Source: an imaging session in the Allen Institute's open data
# Contrast changes which layer 5 cells speak

A plain grey screen did not quieten the output layer of this mouse's visual cortex. Ten of 67 pyramidal cells supplied about half of the activity, and one of them alone nearly a fifth. When a strong grating appeared, those ten fell to less than a third of that level and a different set took over. Between 10% and 80% contrast the summed activity hardly moved, while about half of it passed to different cells.

The session holds two other surprises. Some cells could be followed both at the cell body and in their dendrites just below the brain surface, and in the clearest case the two compartments often parted company. And for at least six minutes the circuit lost much of its visual signal, then recovered just after four cells flared together for the second time.

## The cells and the experiment

Layer 5 pyramidal cells carry the results of cortical processing to other cortical areas, the striatum, the thalamus and the midbrain. They have the highest firing rates among the excitatory cells of mouse primary visual cortex (Senzai and colleagues, Neuron, 2019). Each sends a long dendrite upward that branches into a tuft in layer 1, where feedback from other areas arrives. The Rbp4 line used here labels layer 5 broadly, without separating cells by where they project.

A female mouse, between five and six months old, expressed the calcium indicator GCaMP6f in these cells. A two-photon microscope imaged a 400 µm square of primary visual cortex at eight depths, 9.5 times a second, for 63 minutes. Four planes cut through the tufts, 20–35 µm down. Four lay at 280–370 µm, among the uppermost labelled cell bodies. That is shallow for layer 5, so the cells' identity rests on the line and on their shape. Many cells showed up at more than one depth. Counted once each, 67 had clear calcium transients. "Activity" below means the calcium entry inferred from those transients, which favours bursts over single spikes.

The mouse had no task. It watched 2 s drifting gratings in eight directions, separated by 1 s of grey. One 14-minute block varied contrast from 5% to 80% at a drift rate of 1 Hz. Another varied drift rate from 1 to 15 Hz at 80% contrast. After six minutes of grey, both blocks were repeated. The mouse ran for 91% of the session, at a median of 37 cm/s, so this is a picture of cortex during locomotion.

The usual tuning was present. Of the 67 cells, 56 responded differently to different directions. Most answered both directions along one axis, and only 16 favoured one direction over its opposite by more than twofold.

## Contrast hands activity from one group to another

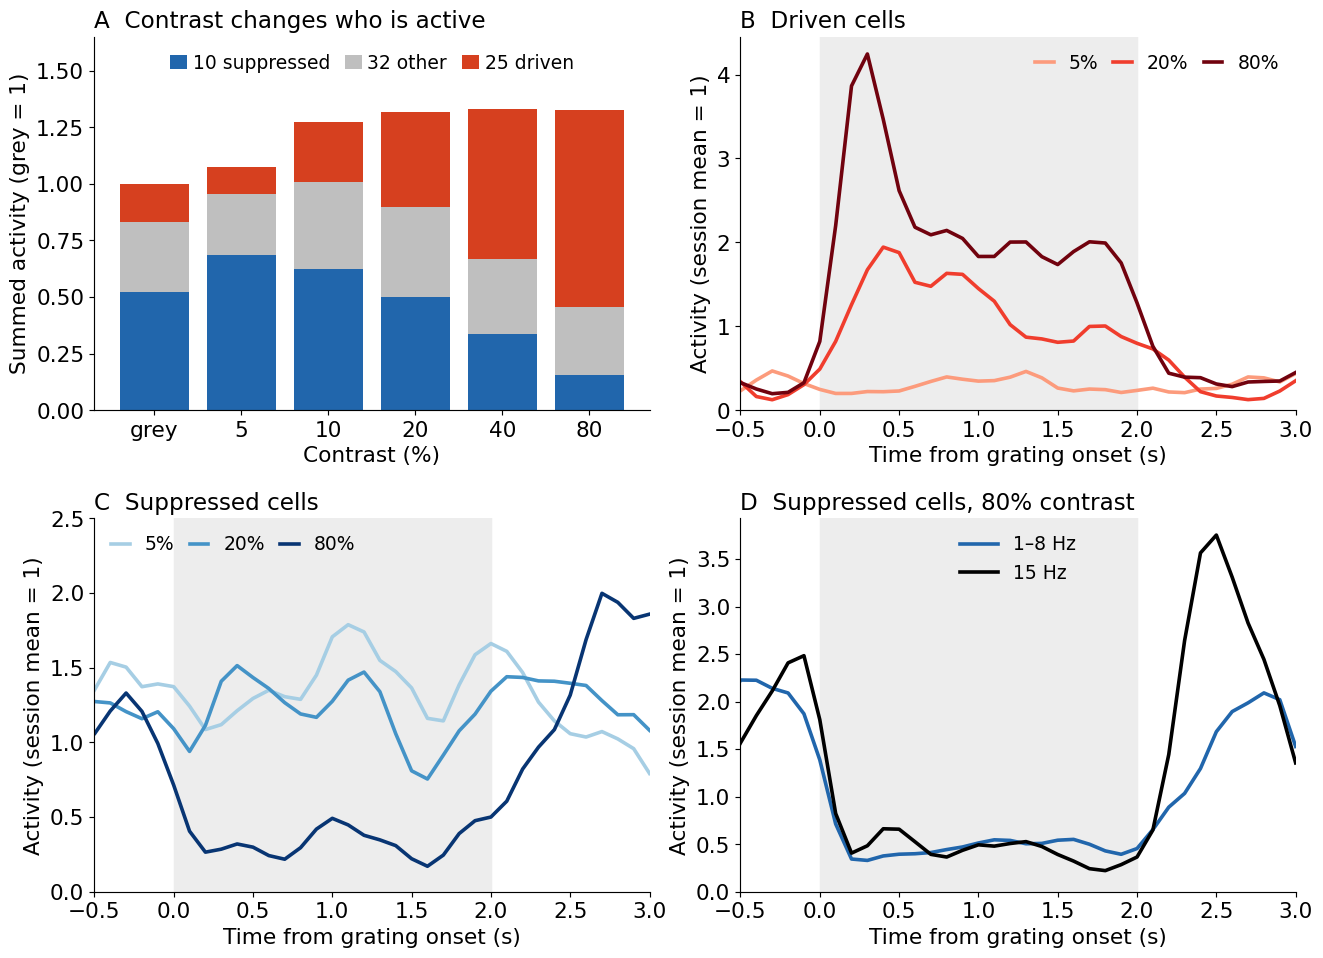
Twenty-five cells grew more active with contrast, ten grew less active, and 32 showed no reliable trend. From 5% to 80% contrast, the driven cells increased their activity eightfold, while the suppressed cells lost three quarters of theirs. The suppressed group's share of all activity fell from 64% to 12%. The driven group's share rose from 11% to 66% (panel A).

The groups already differed with nothing to look at. During the long grey period, the typical suppressed cell was about 17 times as active as the typical driven cell. Strong gratings pushed eight of the ten to less than half of their grey-screen level.

The two changes nearly cancelled. Summed activity rose by 24% from 5% to 80% contrast, and by only 4% from 10% to 80%. The balance is approximate, however, and rests on a few very active cells. Over the full contrast range the rise was 60% without the single most active cell, and nearly twofold when every cell counted equally. It was about 70% in the first block and absent in the second. The neuropil, the mesh of labelled dendrites and axons, did not level off: its response in layer 1 grew 1.9-fold between 20% and 80% contrast.

The exchange itself was repeatable. Cells that were suppressed in one contrast block lost half or more of their activity across contrasts in the other, and driven cells gained four- to twelvefold. The suppression survived allowance for running speed and was visible before any neuropil subtraction. Nor were these running cells and resting cells. In the rare still trials both groups weakened, the driven cells to about 60% and the suppressed cells to about 40% of their running level.

A survey with similar gratings found that layer 5 cells almost exclusively prefer high contrast (Millman and colleagues, eLife, 2020). The driven cells fit that picture, and the busiest cells here do not. The same survey showed that somatostatin interneurons respond at high contrast, whereas VIP interneurons, which inhibit them, respond at low contrast. A probable mechanism follows. Strong gratings recruit inhibition that holds down spontaneously active cells, and only cells with strong, well-matched excitation break through. No interneurons were recorded here, so this remains an inference.

## The suppressed cells stay tuned, and rebound after fast gratings

The suppressed cells did more than signal an empty screen. Nine of the ten were sensitive to direction. At 5–10% contrast, these ten alone identified which of four orientations was showing on 59% of held-out trials, where chance is 25%. The 25 driven cells, though much quieter, did about as well. At 40–80% contrast the driven cells reached 96%, while the suppressed cells still managed 56%. So contrast adds information about orientation to the driven cells and takes little from the suppressed ones, whose remaining activity stays selective.

Suppression was quick and release was slow. The cells' activity dropped within about 0.2 s of a strong grating's onset and stayed down for its whole duration (panels C and D). After gratings of 1–8 Hz they climbed back gradually. They reached four to five times their suppressed level about 0.8 s after the offset, just before the next grating arrived. That peak was only a little above their activity on blank trials, so much of it is probably simple release.

The fastest gratings were different. After 15 Hz, the group peaked about 0.3 s sooner and twice as high, although the preceding suppression was just as deep. The effect appeared in both blocks and was individually reliable in four cells. One of them contributed heavily, but without it the early return was still about 60% larger than after slower gratings.

The depth of suppression therefore does not by itself set the rebound. One guess is that slow gratings leave behind a lingering inhibition that very fast ones do not. Another is that the end of rapid flicker is itself an excitatory event, passed up from the retina or thalamus.

## A cell body can fire strongly without its tuft

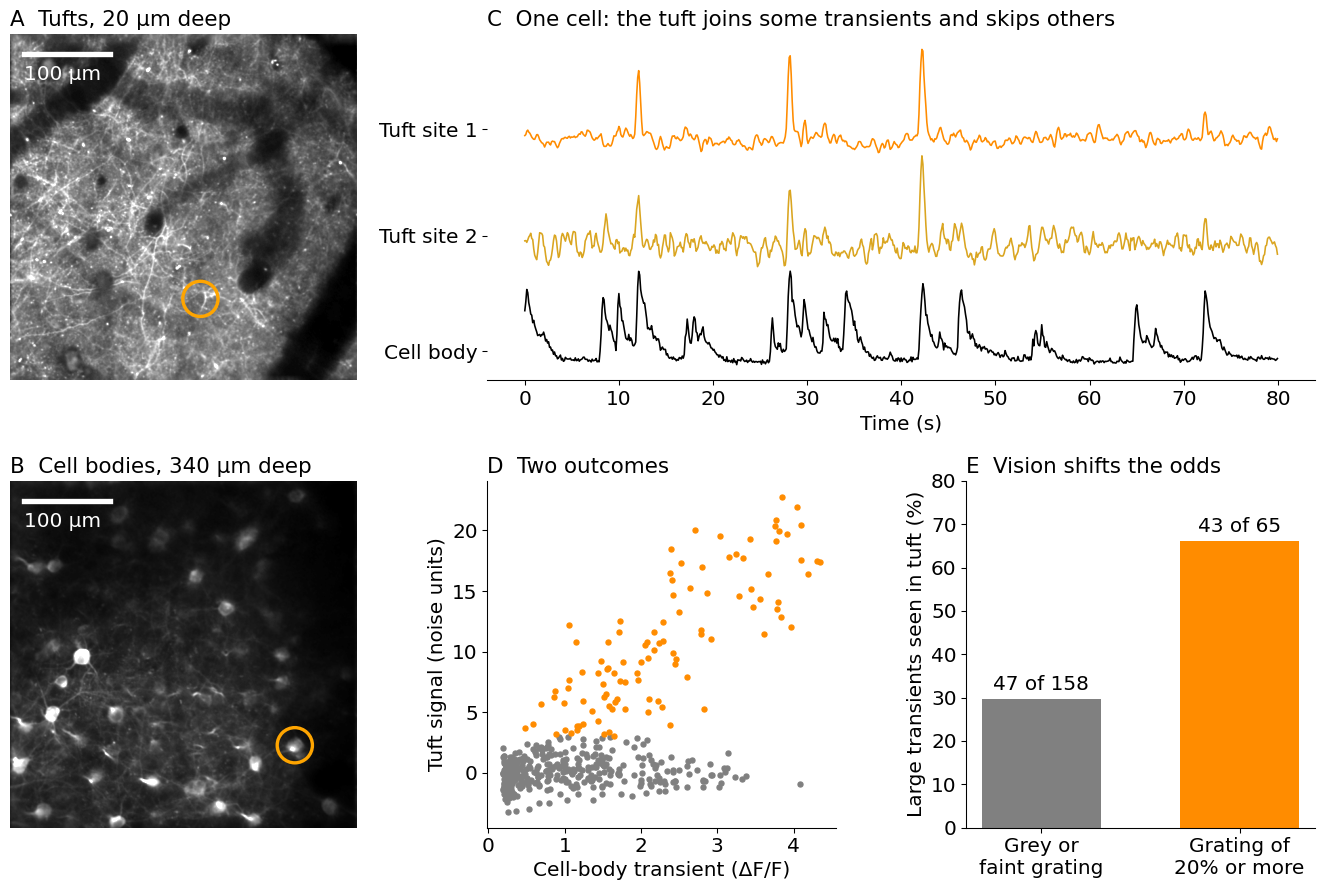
Thirty-three of 76 small patches in layer 1 shared moment-to-moment activity with one of 12 deep partners, beyond anything the stimulus or the general neuropil explained. Eleven partners were cell bodies and one was probably a dendritic trunk. Every patch lay to the same side of its partner, typically about 120 µm away. Parallel dendrites crossing tilted imaging planes would give this pattern. Light leaking between planes would not, because it would appear at the same position. These patches very probably contain the cells' own tufts.

In the five best-matched cell bodies, only 15% of 1,457 transients came with a detectable tuft signal. Size mattered: the fraction rose from 1% for each cell's smallest quarter of transients to 39% for its largest quarter. These are lower bounds, because the patches were dim and covered little of each tuft. The probable trunk was far more tightly coupled, sharing about three quarters of its transients with its tuft.

The clearest cell, one of the suppressed group, shows that detection limits are not the whole story. All 91 of its clear tuft events coincided with activity in the cell body. Yet of the 223 transients in the cell body's larger half, only 90 appeared in the tuft. Transients of matching size and rise speed could come with a large tuft signal or with none (panels C and D). Two sites about 70 µm apart agreed on the outcome 93% of the time, so a wide part of the tuft joined in or stayed out together.

Vision shifted the odds in this cell. During gratings of 20% contrast or more, 66% of large transients involved the tuft. During grey or faint gratings, 30% did, although the transients were the same size on average (panel E). The difference held after allowing for running speed and for a slow drift of focus over the hour. The other cells showed no clear effect of this kind.

Earlier work found that almost all tuft events are shared with the cell body, that about 40% of cell-body events fail to reach the tuft, and that this coupling does not depend on visual stimulation (Francioni and colleagues, eLife, 2019). In slices, the distal dendrite produces a calcium spike only when the cell fires above a critical frequency of roughly 50–100 Hz, or when the tuft is strongly driven. Such a threshold would explain the two outcomes. This one cell may be an exception to the independence from vision. Gratings might supply the tuft with extra input, or pack the same number of spikes into tighter bursts than this imaging can resolve.

## For six minutes the circuit lost much of its visual signal

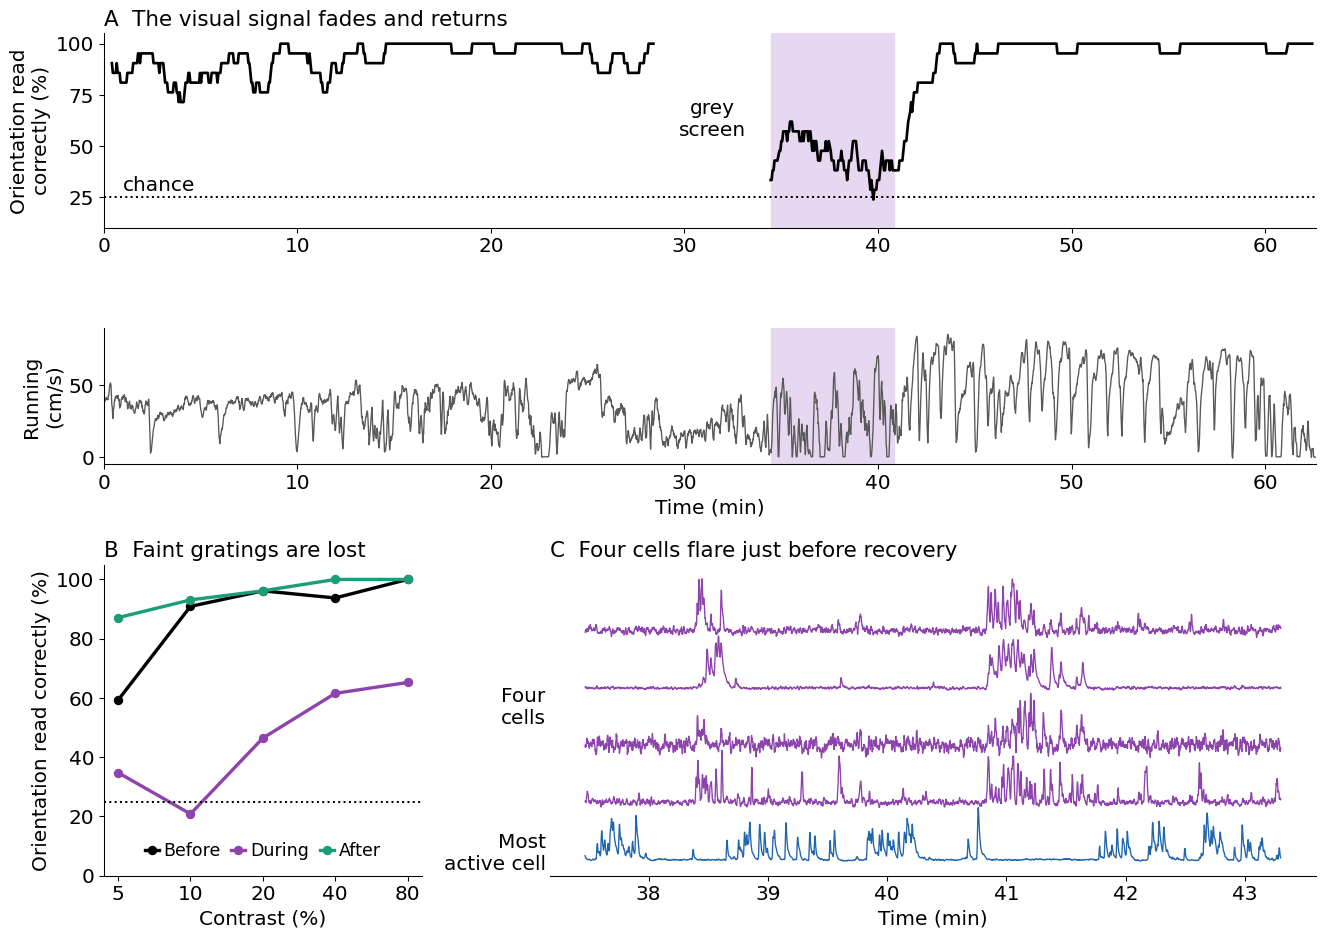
When gratings resumed after the grey period, the cells responded poorly. In the first contrast block, the population had identified orientation on 88% of held-out trials. From about minute 34 to minute 41, with the same set of stimuli, it managed 46%. Then, within a minute or two and in the middle of the block, it recovered, and scored 95% for the remainder. The decline may have begun unseen during the grey period.

Faint gratings suffered most. At 10% contrast, accuracy went from 91% to chance and back to 93% (panel B). The driven cells lost more than half their activity, and the visual response of the deep neuropil shrank to a fifth. An 80% grating now moved the neuropil about as much as a 5–10% grating had before.

The mouse ran in fits and starts during this spell, and running is known to strengthen visual responses. But running explains only part of the loss. At matched speeds, accuracy was 88% before, 64% during and 95% after. At other times, strong gratings were read correctly about 95% of the time even when the mouse stood still. A jump in focus is also unlikely, since the typical cell's brightness changed by less than 1% across the recovery.

The simplest guess is that the eye was partly closed or covered by secretion, which would weaken the image before it reached the brain. One result argues against a pure loss of contrast. Strong gratings still cut the suppressed cells' activity by about two thirds, which faint gratings normally did not do. A drop in arousal that weakened excitation and spared suppression is the other candidate. No view of the eye was available to decide between them.

## Four cells flared twice before the recovery

Four cells, spread over some 360 µm of the deepest plane, became intensely active together twice, for about 16 s and 25 s (panel C). These episodes made up 1% of the session. They held 75%, 65%, 31% and 16% of the four cells' activity for the entire hour. Each cell produced its own sequence of transients while bright neighbours stayed steady, which a shared movement of the tissue would not readily do.

In both episodes the mouse was halting every few seconds, and the four cells were four to five times as active during the halts as during the running between them. Stopping alone was not the trigger, because they barely responded to some 200 halts at other times.

The most active cell in the population did the opposite and fell silent in both episodes. Its second pause lasted 58 s, its longest of the session, although the mouse was moving at an average of 32 cm/s.

The first episode brought no recovery. After the second, visual responses returned, and the mouse began running in fast bouts, with its median speed rising from 23 to 54 cm/s. Movement signals are known to reach visual cortex widely. These four cells may report one particular action performed in the halts, such as grooming the face, which could also have cleared the eye or roused the animal. That is a guess from two episodes noticed after the fact. What the session does show is that a layer 5 cell can be almost silent through an hour of gratings and still be capable of sustained activity.

## A few cells change their preference with speed

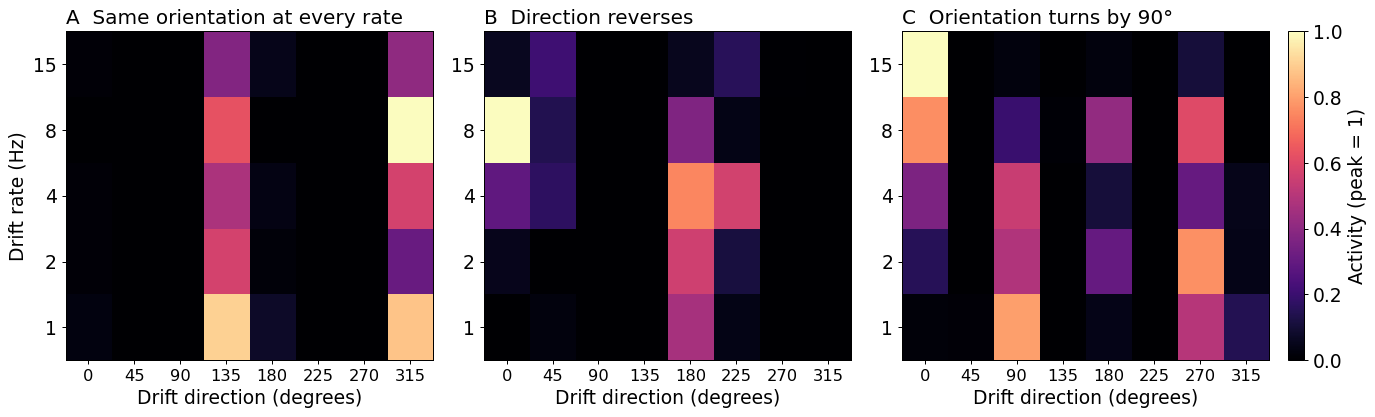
The population covered the whole range of drift rates. Of 51 cells tuned for direction in these blocks, 26 responded best at 1–2 Hz, four at 4 Hz and 21 at 8–15 Hz. Most kept their orientation as speed changed. Among 31 cells tuned at both slow and fast rates, 26 stayed within 22.5° (panel A).

Three cells reversed their preferred direction, where chance would give fewer than one. The clearest favoured one direction about 17-fold at 1–2 Hz, then favoured the opposite direction nearly threefold at 8 Hz (panel B). It reversed in both blocks, half an hour apart; the other two were weaker cases. Direction selectivity is thought to arise from spatially offset inputs with different delays, and a fixed delay can favour the opposite direction once it exceeds half a stimulus cycle. At 8 Hz, half a cycle is about 60 ms, so a modest delay could be enough.

Two other cells, about 130 µm apart, clearly turned their preferred orientation by nearly a right angle. They preferred vertical drift at slow rates and horizontal drift at 15 Hz, and largely ignored the diagonals. One did so in both blocks (panel C), while the other had lost its slow vertical response by the second. In each, both responses appeared in similar proportion at a second depth, which argues against two overlapping cells.

Orientation tuning in mouse visual cortex is known to depend on stripe width (Ayzenshtat and colleagues, eNeuro, 2016). In these two cells it depended on speed. A smooth rotation should pass through the diagonals, so they may instead combine two separate inputs, one slow and one fast, tuned to perpendicular axes.

## Adaptation is brief, and preferences last the hour

Driven cells adapted within a single slow grating. At 1 Hz they peaked about 0.3 s after onset, and their activity in the final second was 69% of that in the first. At 8 Hz the decline was smaller, some 10–20%. Adaptation here is therefore mostly the fading of an onset burst that slow gratings evoke best, plausibly through synaptic depression or delayed inhibition.

Little carried over the 1 s gap. After a strong grating of the same orientation, driven cells gave 94% of their usual response, against 104% after other orientations, a difference at the edge of reliability. The population's mean activity in the last block was 106% of that in the matching earlier block, though the mouse was running faster by then.

Preferred orientations mostly held. Between the two halves of the session, 43 of the 56 tuned cells stayed within 22.5°. The median shift was 8°, compared with 4° between interleaved trials, which leaves room for a little real change. Measured response size was much less stable: 11 of the 25 driven cells changed more than twofold between the two drift-rate blocks. But the focus drifted enough to produce changes of that size, and one cell seen at two depths could appear to strengthen at one and weaken at the other. These shifts cannot be taken as plasticity or as an effect of the animal's state.

## What this session adds

In this one running mouse, the summed calcium activity of these layer 5 cells said little about contrast above 10–20%. If their spikes follow the same pattern, a target that merely summed them would learn little about contrast, while one that distinguished the spontaneously active cells from the quiet ones would learn a great deal. Layer 5 contains cells that project within the forebrain and cells that project to the brainstem, and it is tempting to match the two groups to those classes. The recording cannot do so, because the cells' targets were not identified.

